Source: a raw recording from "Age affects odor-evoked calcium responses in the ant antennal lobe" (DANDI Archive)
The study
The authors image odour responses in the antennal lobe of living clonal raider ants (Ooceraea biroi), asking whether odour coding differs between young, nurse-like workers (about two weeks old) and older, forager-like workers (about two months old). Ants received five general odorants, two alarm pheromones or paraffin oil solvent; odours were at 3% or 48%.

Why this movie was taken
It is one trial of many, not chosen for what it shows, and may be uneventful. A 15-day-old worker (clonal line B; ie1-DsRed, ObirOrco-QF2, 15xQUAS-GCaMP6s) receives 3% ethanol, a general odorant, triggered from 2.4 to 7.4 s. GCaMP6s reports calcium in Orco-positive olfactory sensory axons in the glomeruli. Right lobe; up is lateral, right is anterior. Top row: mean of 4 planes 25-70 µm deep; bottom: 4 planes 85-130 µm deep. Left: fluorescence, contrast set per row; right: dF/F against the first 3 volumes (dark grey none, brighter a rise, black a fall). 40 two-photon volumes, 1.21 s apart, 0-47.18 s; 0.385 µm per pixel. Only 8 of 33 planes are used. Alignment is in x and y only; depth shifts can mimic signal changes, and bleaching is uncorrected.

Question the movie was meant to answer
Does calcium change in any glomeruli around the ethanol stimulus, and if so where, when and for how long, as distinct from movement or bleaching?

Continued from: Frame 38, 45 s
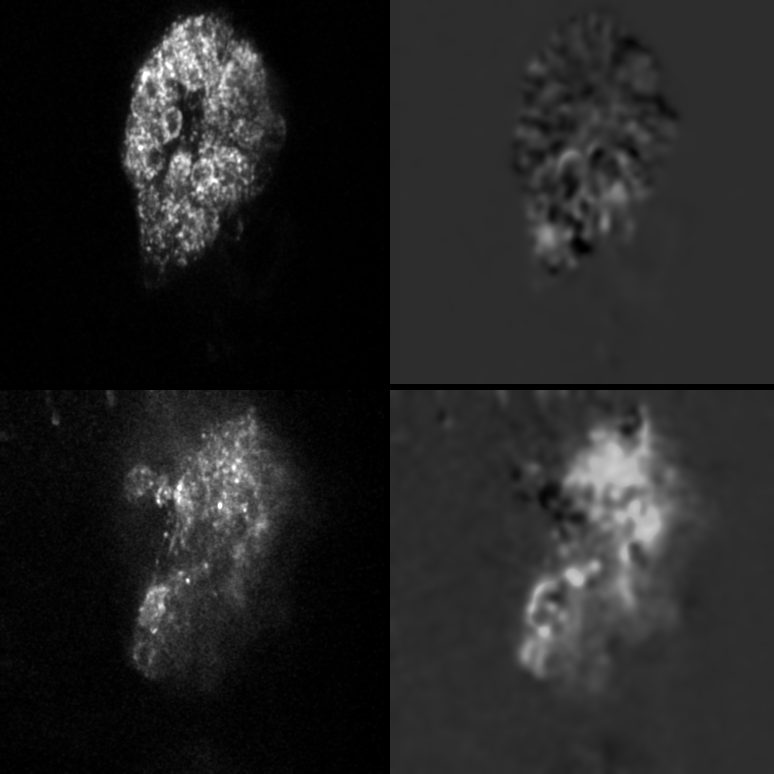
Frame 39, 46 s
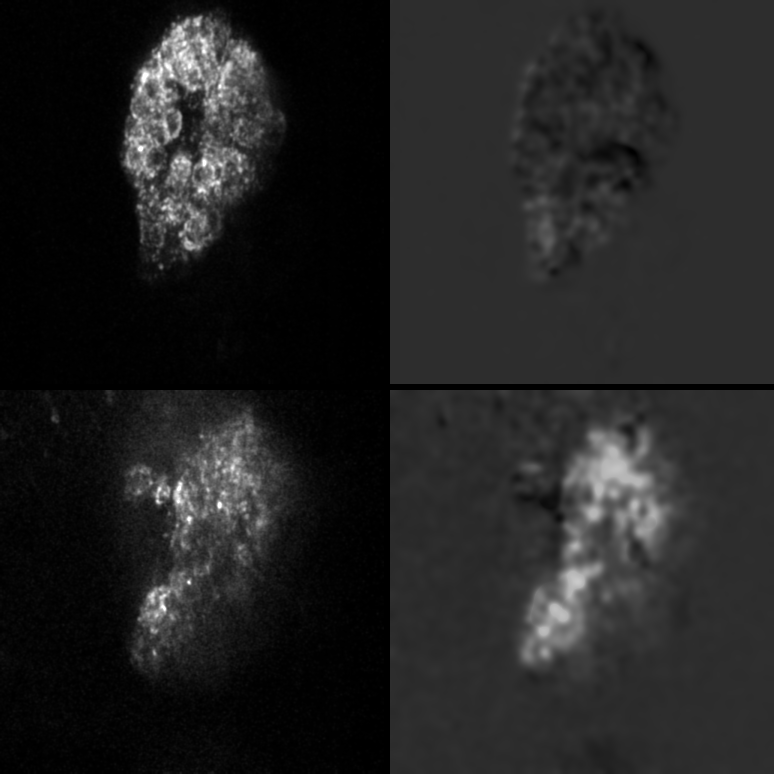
The antennal lobe springs back toward its near-rest position within about one volume, so its sensory axons can again be compared with their own baseline. In the shallow slab, the outlined glomerulus near the medial tip reappears and most of the rise-and-fall mosaic collapses, as at 31 to 33 s. This supports a lobe that moves repeatedly between two positions. The posterior-medial strip is still raised, and a curved fall remains along the border of the glomeruli anterior-medial to the core, probably from incomplete return rather than inhibition.

In the deep slab, the hollow medial ring fills with puncta, the anterior strand fades, and a chain of terminals joins the medial cluster to the anterior-lateral glomeruli. Calcium could not swap these structures so quickly, so this exchange is movement. The deep rise nevertheless survives both positions, at nearly half above rest, while the posterior terminals beside it sit at their resting level. That makes sustained calcium the better explanation for the rise. No glomerulus shows a convincing ethanol-locked response, though movement during the stimulus could have hidden a brief one.

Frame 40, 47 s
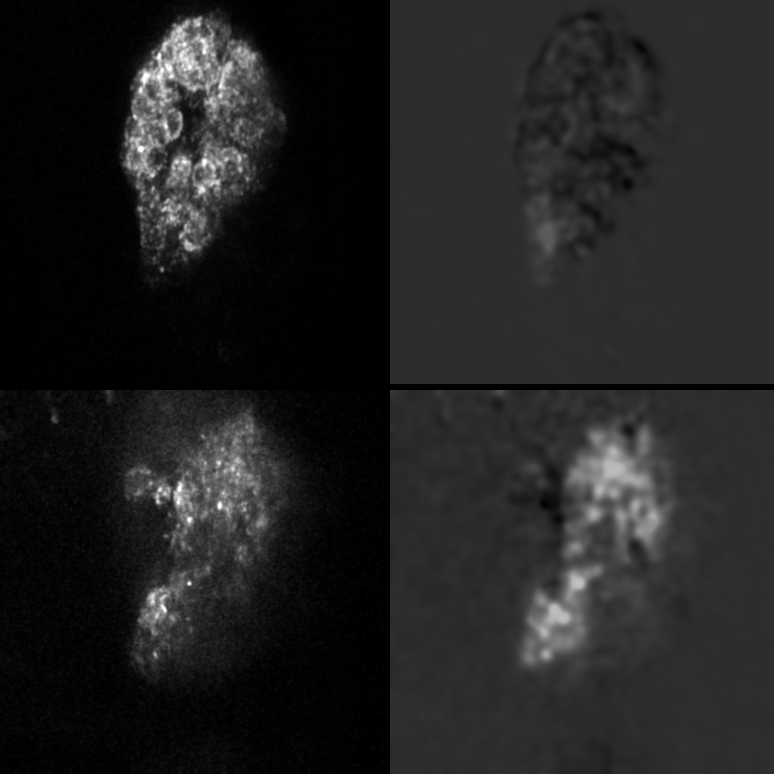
The antennal lobe stays near its rest position as the trial ends, and the deep sensory axons still hold part of their calcium rise, about 40 s after the ethanol trigger ended. The medial cluster, the chain and the anterior-lateral glomeruli keep their form and remain about 40% above rest, a little lower than at 46 s. The deep posterior terminals beside them have almost exactly their starting pattern and brightness. A signal that outlasts every jolt, in tissue that has come back to its starting section, most likely reflects slow calcium in these terminals, although local deformation cannot be excluded.

In the shallow slab, the outlined glomerulus near the medial tip loses some of its rim, and the curved fall beside the core breaks into scattered weak falls, as expected if the tissue is still settling. The posterior-medial strip remains raised. Bleaching may contribute to the mild general fall.

This trial therefore shows a probable slow calcium rise in deep glomeruli, but not an ethanol-locked one: it began after the odour window and far outlasted it. A prompt response cannot be ruled out, because the lobe moved during the stimulus itself.

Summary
Orco-positive olfactory sensory neurons send axons from the antenna into antennal lobe glomeruli, where GCaMP6s reports calcium in their terminals. At 0 s the lobe was at rest, with densely labelled shallow glomeruli and a sparser deep slab. Through 5 s, signals changed only weakly. At 6-7 s, late in the ethanol trigger, the lobe jolted, first in the deep slab and then in the shallow one, and it drifted back toward rest from 10 to 24 s. Further jolts came near 18, 30 and 44 s; the last two reached almost the same displaced position.

From 10-12 s, deep medial and anterior-lateral glomeruli brightened. They reached about 1.8 and 2 times rest by 24 s, then weakened slowly to about 1.4 times rest at 47 s, a decline lasting tens of seconds. The rise grew while the lobe was returning to its starting section, and it survived each later jolt. A slow calcium rise is the best explanation, although local deformation may have contributed.

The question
The movie answers partly. Deep medial and anterior-lateral glomeruli show a probable calcium rise that starts about 3 s after the trigger ended, peaks between about 20 and 30 s and is still present at 47 s. Deep posterior terminals next to them regain their resting form and stay within about 10% of resting brightness, so neither movement nor bleaching explains the rise well. A strip at the posterior-medial edge of the shallow slab, overlying the deep medial cluster, rises and declines with it; other shallow glomeruli show no convincing sustained response. The patchwork at 7-12 s is mainly movement.

The link to ethanol is weak. In another 3% ethanol trial of the same ant, and in a propionic acid trial, the same deep glomeruli showed no such rise and instead dimmed by about a fifth to a third. The lobe moved in those trials too, once into a shallow section closely matching this trial's at 16-17 s, without deep brightening. That argues against depth shift as the cause, and equally against a reliable ethanol response. The order of the trials is not known, and no solvent trial was available. The jolt could hide a brief response.

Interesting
1. Deep glomeruli rise while posterior neighbours do not. This could mean slow, selective sensory input, spontaneous activity or modulation of terminals, perhaps linked to whatever made the lobe jolt a few seconds earlier. Confidence is fairly high for calcium and low for ethanol as its cause. Repeated ethanol and solvent trials, measured odour arrival, and full-stack alignment using ie1-DsRed, if it labels suitable structures, would test this.

2. The larger jolts come 11-13 s apart, including the one during ethanol. Muscle contraction or haemolymph pumping could cause them. Confidence is high that the lobe moves repeatedly between two positions, but a 12 s rhythm is not supported: in the same ant's other trials the shifts were irregular, one trial staying still for its first 20 s. Faster imaging alongside body movement, with and without odour, would test it.

3. Several glomeruli have rim-rich labelling. Orco axon terminals may concentrate in an outer shell, as honeybee axons from one sensillum type do [PMC4148592]. Confidence is moderate, because averaging planes can alter rings. High-resolution stacks with presynaptic and projection neuron labels would test it.

